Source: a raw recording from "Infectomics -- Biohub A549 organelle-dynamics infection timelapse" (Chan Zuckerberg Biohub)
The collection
Live A549 human lung adenocarcinoma cells carrying fluorescent reporters are filmed on Mantis, a correlative label-free and light-sheet microscope, uninfected or with Zika or dengue virus, to follow organelles and cell state over time. With this marker there are four fields of dengue (well B2) and four of uninfected control (well B1). Fields of one well can overlap, so they are not independent replicates.

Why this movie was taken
It is one dengue field, MOI 5, recorded as part of the series and not chosen for what it shows; it may be uneventful. Top: fluorescence, green = H2B (nucleus), magenta = CAAX (plasma membrane), an archive projection that may not span the whole cell depth, gamma 0.7, fixed contrast; the brightest parts can saturate. Bottom: label-free phase of the same field, one plane. No channel reports which cells are infected. 125 frames, 10 min apart, from 3 h to 23.67 h after infection (taking the archive's 'hours post perturbation' as the first frame); virus addition is not filmed. 0.191 µm per pixel. No correction for bleaching, drift or focus.
Question the movie can be used to ask: do the nuclei, plasma membranes and phase appearance of cells in a dengue-exposed well change over this period, and if so how and when, compared with the uninfected wells?

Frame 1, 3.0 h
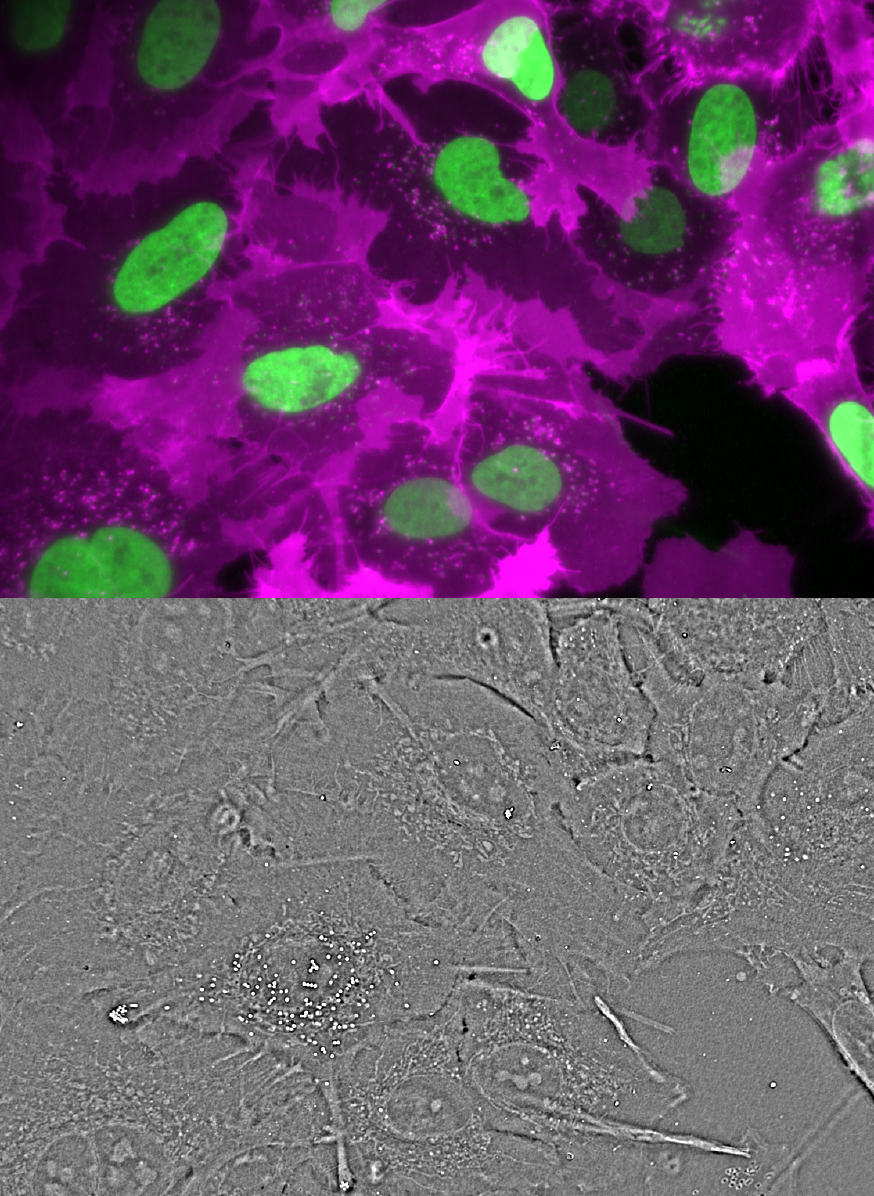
These A549 cells, flat epithelial cells from a lung tumour, form a loose sheet in which each cell crawls and extends thin lamellae over or under its neighbours. H2B binds DNA in nucleosomes, so it reports chromatin and nuclear shape. CAAX, a lipid-anchored tag, follows the plasma membrane and some internal membranes. Dengue is an RNA virus that, in other work, enters by endocytosis, replicates on remodelled ER near the nucleus, and takes many hours to release progeny. The movie can therefore test whether nuclei, cell edges or cytoplasm change as a cycle would proceed, though nothing here marks an infected cell.

At 3 h most cells look spread and attached, with smooth interphase nuclei, some indented, and nucleoli visible in phase. H2B brightness differs between cells, probably through unequal reporter expression. One cell at the upper right edge is instead in mitosis: its H2B is resolved into short, bright rods, as condensed chromosomes look in prometaphase, and its rounded border hangs on CAAX-bright retraction fibres. CAAX is also brighter where lamellae overlap, while perinuclear puncta are probably endosomes. Cells border an open gap with broad lamellae, space they could migrate into. One cell holds many highly refractile granules around its nucleus, perhaps lipid droplets or lysosomes; this alone is not evidence of infection. I see no nuclear fragmentation, so this serves as an early reference, not a pre-infection baseline.

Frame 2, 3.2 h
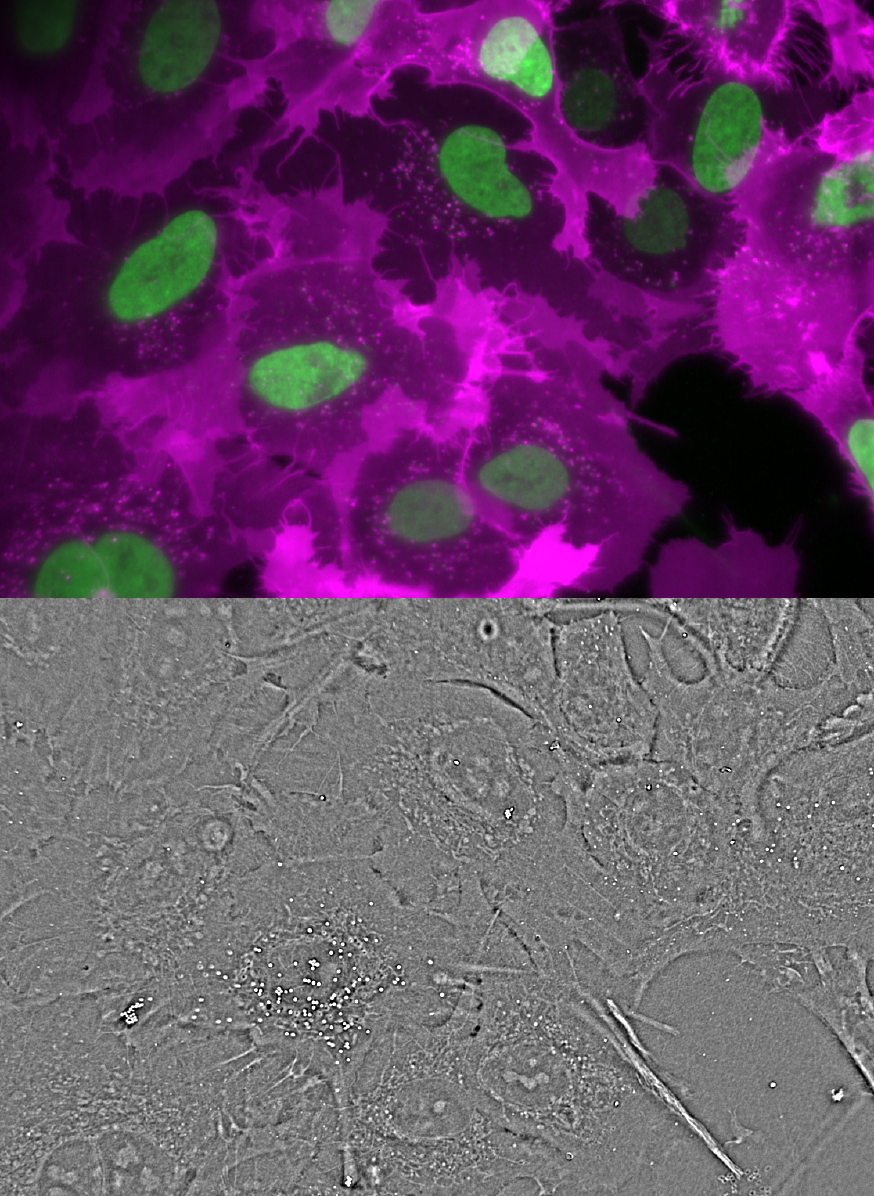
The cells are mostly reshaping their edges, at the pace expected of actin-driven protrusion and retraction over ten minutes. Between the granule-rich cell and its neighbours, the strongly CAAX-positive process has broadened into ruffled sheets, and its long spikes have shortened, probably as lamella fills in between filopodia while others withdraw. The cell to the right of the gap has shifted away, slightly widening the open space. Other nuclei moved only a few micrometres and in different directions, so the cells are moving individually.

The dividing cell at the upper right edge is advancing through mitosis. Its chromosomes, spread in a broad band at 3.0 h, have drawn into a narrower, more compact mass, which fits alignment towards a metaphase plate, though the plate could also have turned and is partly cut off by the field edge. Its border has pulled further inward, leaving a wider fringe of CAAX-bright retraction fibres that keep it anchored. Elsewhere, nuclei keep interphase shapes and the granules persist. Nothing here points to infection; uninfected cells remodel edges and divide in this way too.

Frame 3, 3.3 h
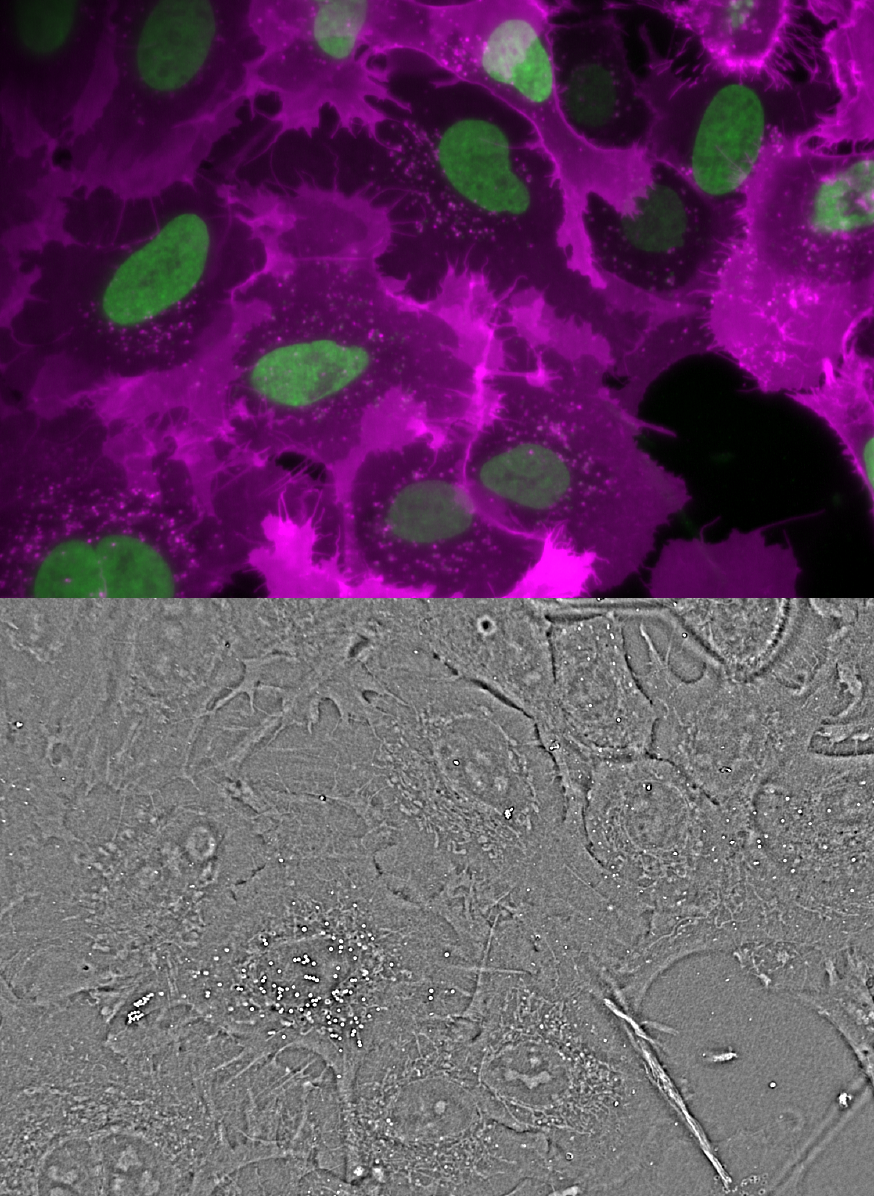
The cells are still remodelling their edges without shared direction, with local advance balanced by local withdrawal. At the gap's upper left corner, a thin lamella has closed the link to a small side notch, leaving it as a separate hole, while the cell to the right keeps moving away. The cell below has a longer fine process across the bare substrate, probably a filopodium, though its broad edge has hardly advanced. The ruffled sheets beside the granule-rich cell have partly withdrawn toward a narrow, bright seam, so their spreading was transient. The top-centre cell has spread a broader, spiky lamella downward.

The mitotic cell at the upper right edge now has a smoother, thicker phase border above radiating membrane fibres, as cortical tension rounds it up. The part of its H2B still in view remains a column of separate, rod-like chromosomes with no nuclear outline, so it has not yet exited mitosis. The other nuclei keep interphase shapes, and no infection-linked change is evident.

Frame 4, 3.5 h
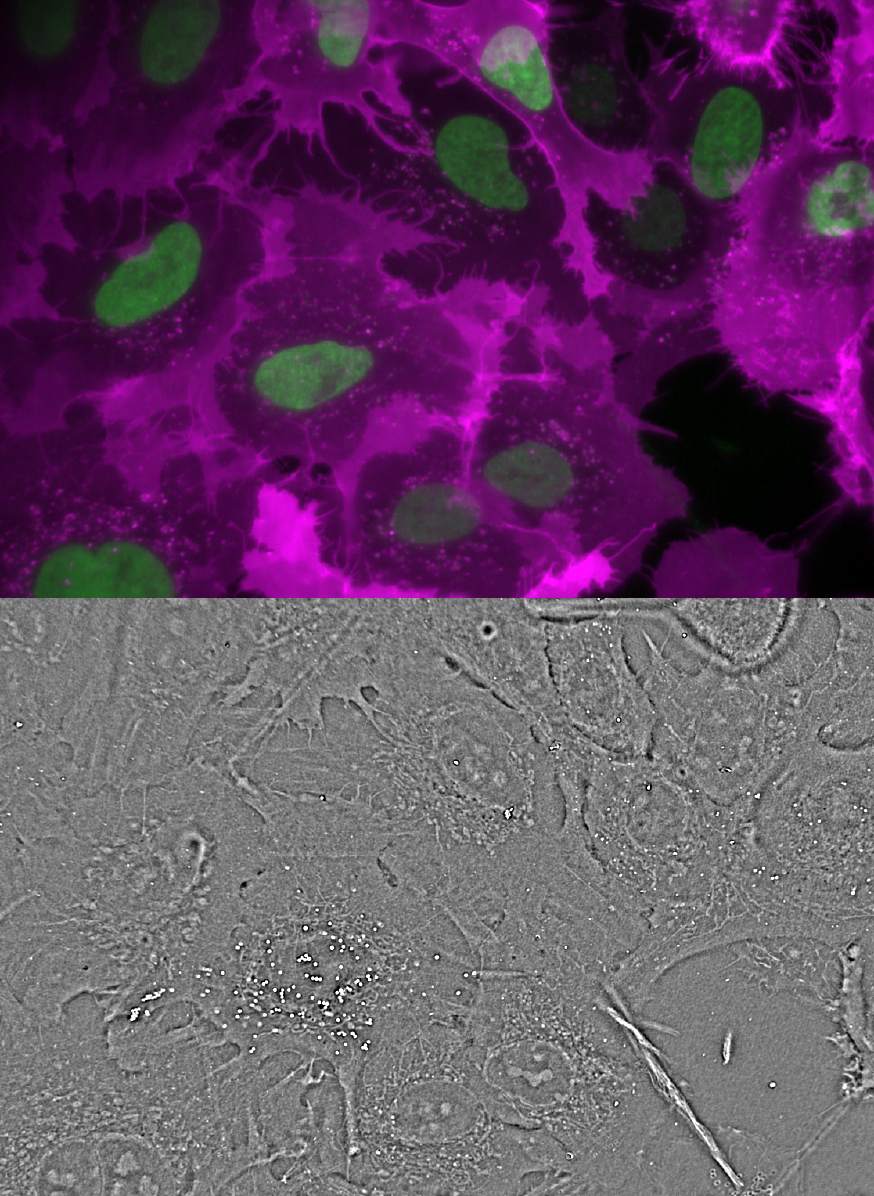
The sheet's edges are still trading ground, and a lamella is now expanding into the space between the granule-rich cell and its upper right neighbour. Its rounded front has become a pointed sheet about 10 µm further out, roughly 1 µm/min, a pace that fits actin-driven protrusion. Meanwhile the top-centre cell has pulled back the lamella it had just spread, leaving arms and thin, branched strands that are probably retraction fibres still anchored to the substrate, so that advance was transient too. Below the granule-rich cell, the strongly CAAX-positive cell has filled in among its spikes to form a broad sheet, and a thin strand now divides the nearby hole in two.

The mitotic cell's phase border has grown a thicker halo over its anchoring fibres, so it is fully rounded, while its chromosomes have mostly slipped past the field edge and leave only a hazy H2B patch. The left-hand nucleus has gained a shallow indentation beside a CAAX-rich patch, perhaps pressure from perinuclear membranes. Neither change identifies infection.

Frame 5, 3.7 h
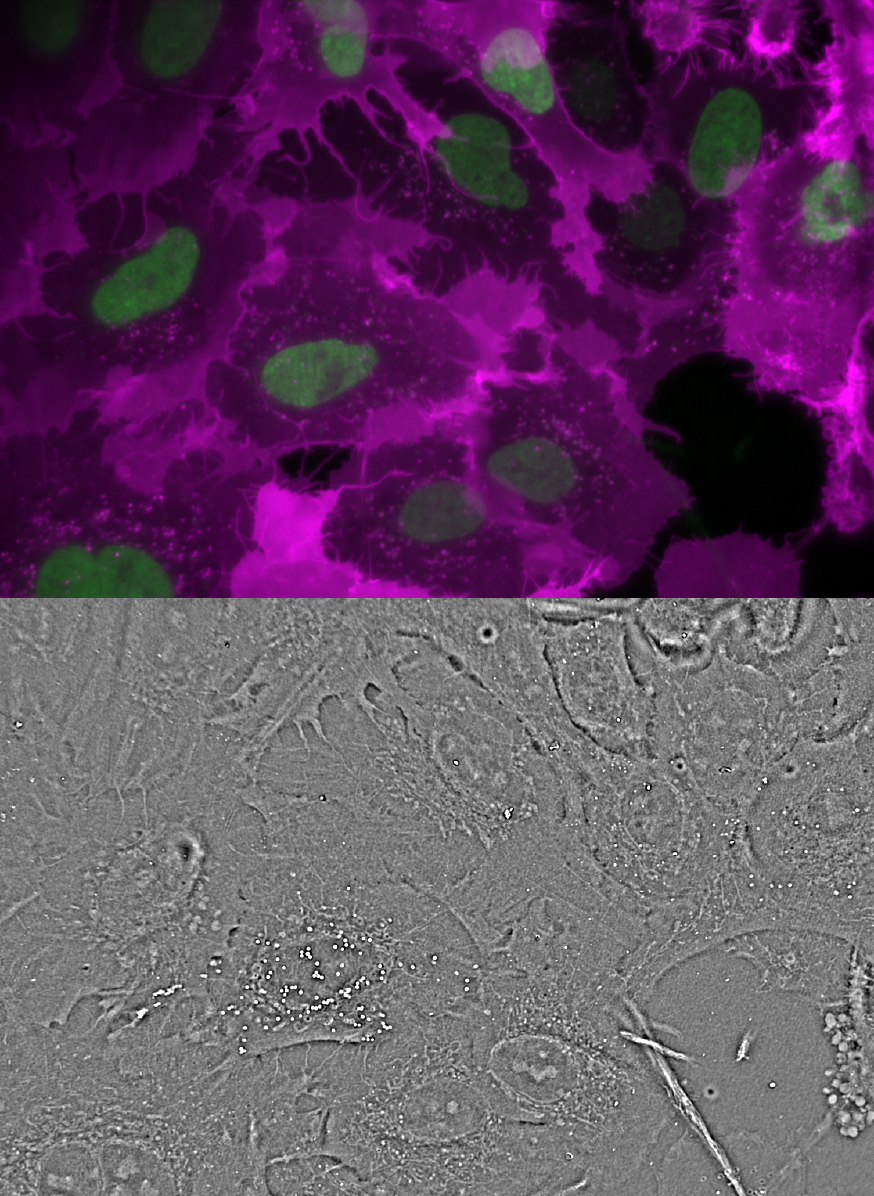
The mitotic cell at the upper right edge has divided. Its single domed outline has become two smaller rounded bodies, each with its own CAAX-bright fringe of retraction fibres and a separate halo in phase. Coming straight after condensed chromosomes, two similar lobes within ten minutes fit cytokinesis, in which an actomyosin ring pinches the cell in two while the fibres hold the daughters to the substrate. Their chromatin is barely in view, and the furrow lies at the field edge, so the last steps of separation are not resolved.

On the right side of the gap, the cell margin has swollen into a cluster of round, membrane-bound bubbles, roughly 2–3 µm across, where it was a ruffled ridge before. These are probably blebs, formed when cortical contraction pushes membrane off the actin cortex. They could reflect a retracting edge or early cell death. The oval interphase nucleus that lay at this margin has slid past the field edge as the cell moved away, so its present state is unknown; neither cause is specific to dengue.

Below the granule-rich cell, the strand dividing the hole has withdrawn, leaving one larger opening.

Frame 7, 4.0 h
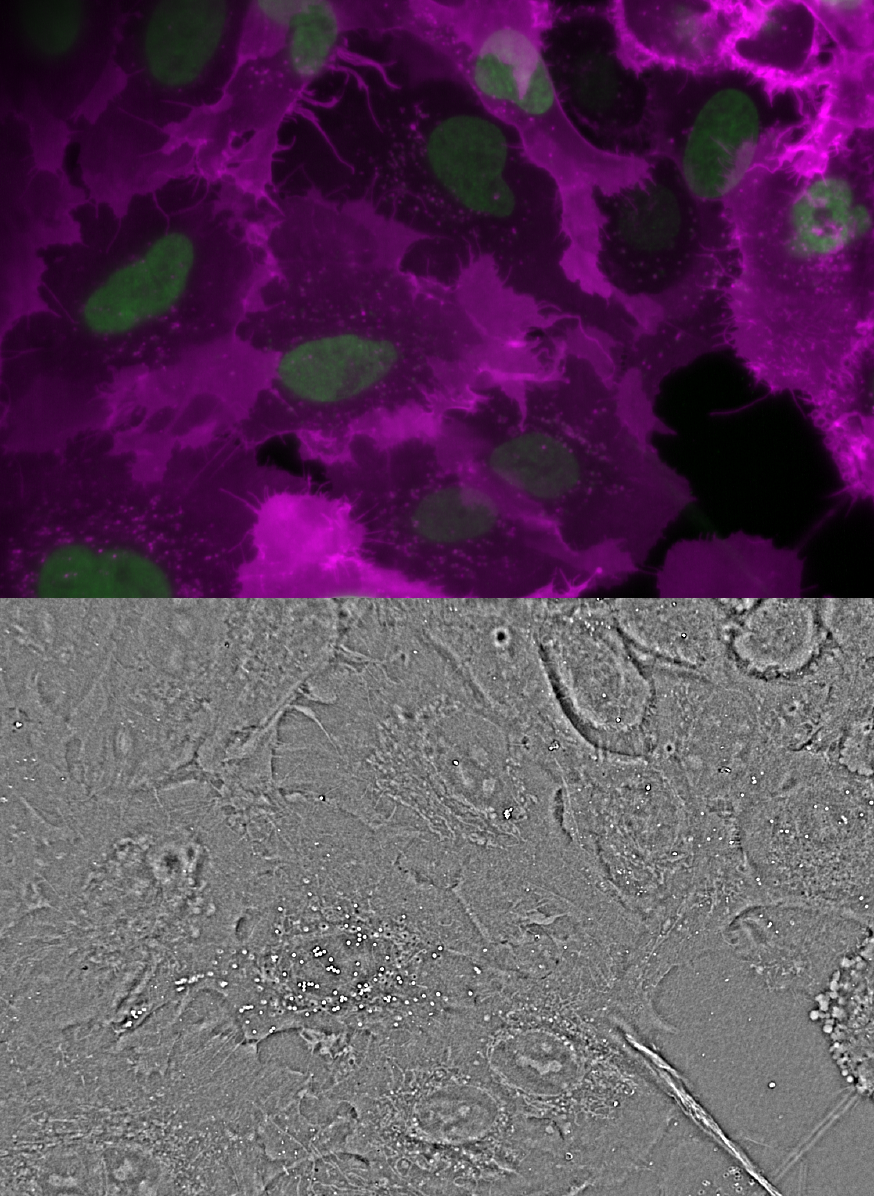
The two daughters at the upper right are leaving mitosis and enlarging again as they re-adhere and flatten. Both were small and fringed by fibres at 3.7 h. Now each has a wider outline with a CAAX-bright rim, and each holds H2B: small, dense clumps at 3.8 h that have become larger and hazier by 4.0 h, as decondensing telophase chromatin does while nuclei re-form.

Beside them, a cell with dim reporters has drawn in its border, which shows a thick dark edge in phase. It may be pulled by its dividing neighbours or contracting by itself.

The blebbing cell right of the gap is contracting. Its bubbled margin has drawn back into a thicker, rounded front, trailing one long strand across bare substrate, probably a retraction fibre. Blebs remain along this front, so cortical tension is probably high; detachment and early death remain possible.

The top-centre cell has withdrawn the arm that overlay its neighbour's nucleus, leaving curled strands. Above the gap, one nucleus is ring-like, with gaps in its H2B, but it already looked so at 3.0 h. Nothing points specifically to dengue.

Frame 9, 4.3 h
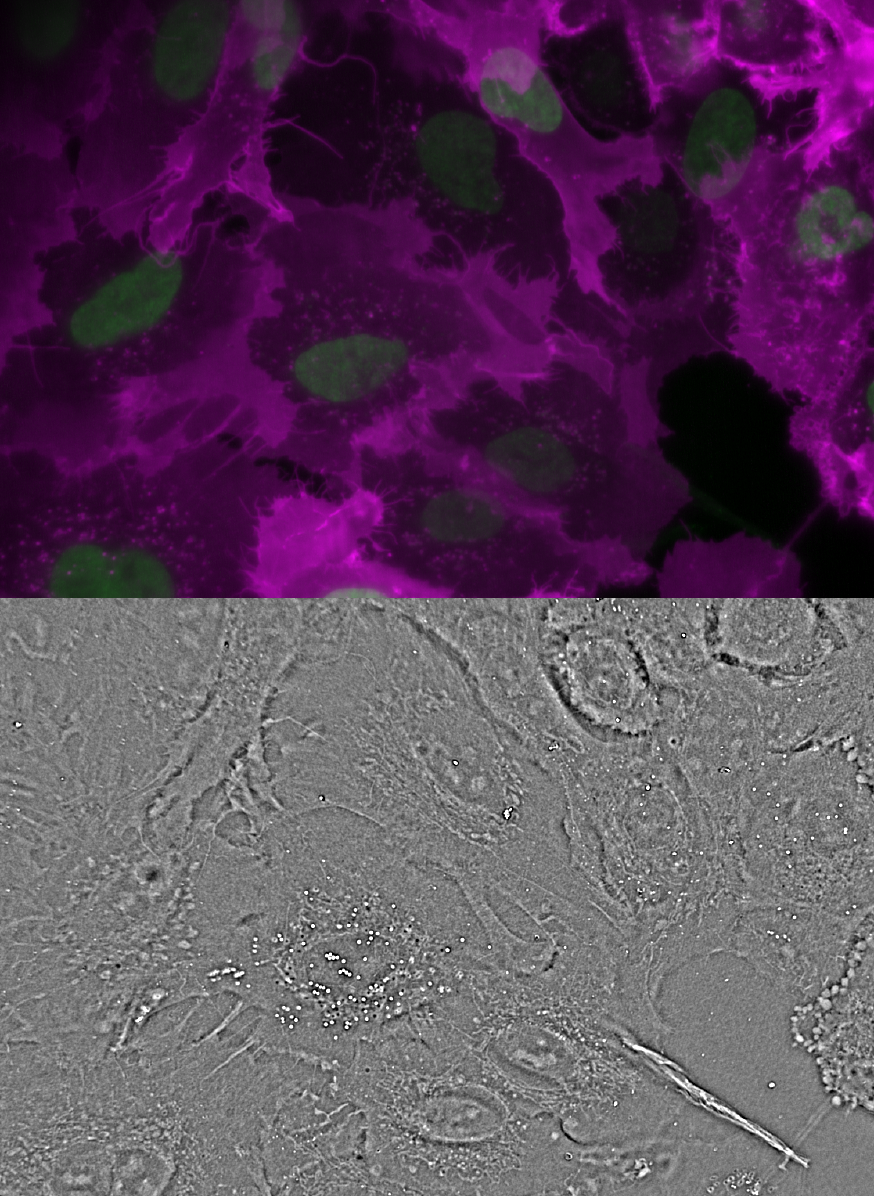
The two upper right daughters are rebuilding interphase nuclei. Their H2B has spread from hazy clumps at 4.0 h into larger, smoother, elongated bodies, and their CAAX fringes are less prominent, as expected while chromatin decondenses and the cells flatten after division. Both remain partly cut off by the field edge.

The dim-reporter cell beside them has contracted further into a compact oval with a domed, beaded phase border, probably small blebs under raised cortical tension. It has no condensed chromatin, so this does not look like mitosis.

The blebbing cell beside the gap has moved its margin back over the substrate by about 4 µm, with smaller blebs still lining it. Blebbing that persists without visible detachment could accompany spreading or movement, but does not rule out early injury.

The top-centre cell has redirected its protrusion, driving a CAAX-rich arm toward the left-hand nucleus while its opposite strands thin out. The granule-rich cell's nucleus has shifted about 2 µm rightward, leaving taut fibres behind its left edge, probably under traction. The hole below it has nearly closed, broken up by thin membrane. None of this identifies infection.

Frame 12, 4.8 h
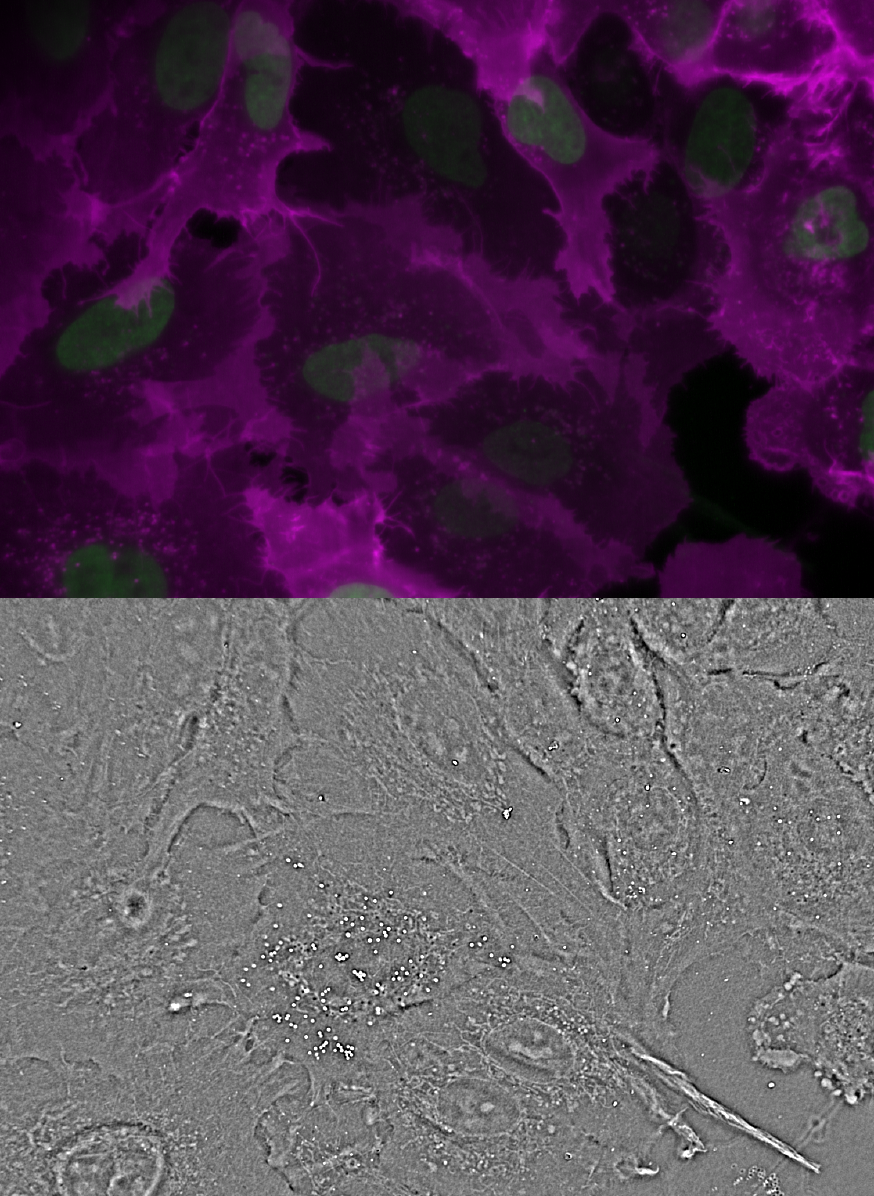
The formerly blebbing cell beside the gap has switched to spreading. Its upper margin first put out a small lobe at 4.7 h, then extended a broad, rounded lamella by 4.8 h, about 8 µm beyond its 4.3 h position. The row of round blebs along this front has largely given way to a ruffled edge with lower CAAX signal than the old margin, probably as folded membrane flattens out and actin polymerisation pushes it forward. Some blebs remain below. Such coordinated advance makes early death less likely.

The two upper right daughters have completed their return to interphase: their H2B now forms smooth, rounded nuclei, their thick phase borders have thinned, and their CAAX fringes have merged into a bright boundary. The dim-reporter cell next to them stays compact and beaded instead of respreading, so its contraction is lasting.

The top-centre cell's arm has narrowed and now ends over the left-hand nucleus. In the ring-shaped nucleus, bright CAAX spots lie within the opening, probably perinuclear membranes such as Golgi or endosomes. Nothing here is specific to dengue.

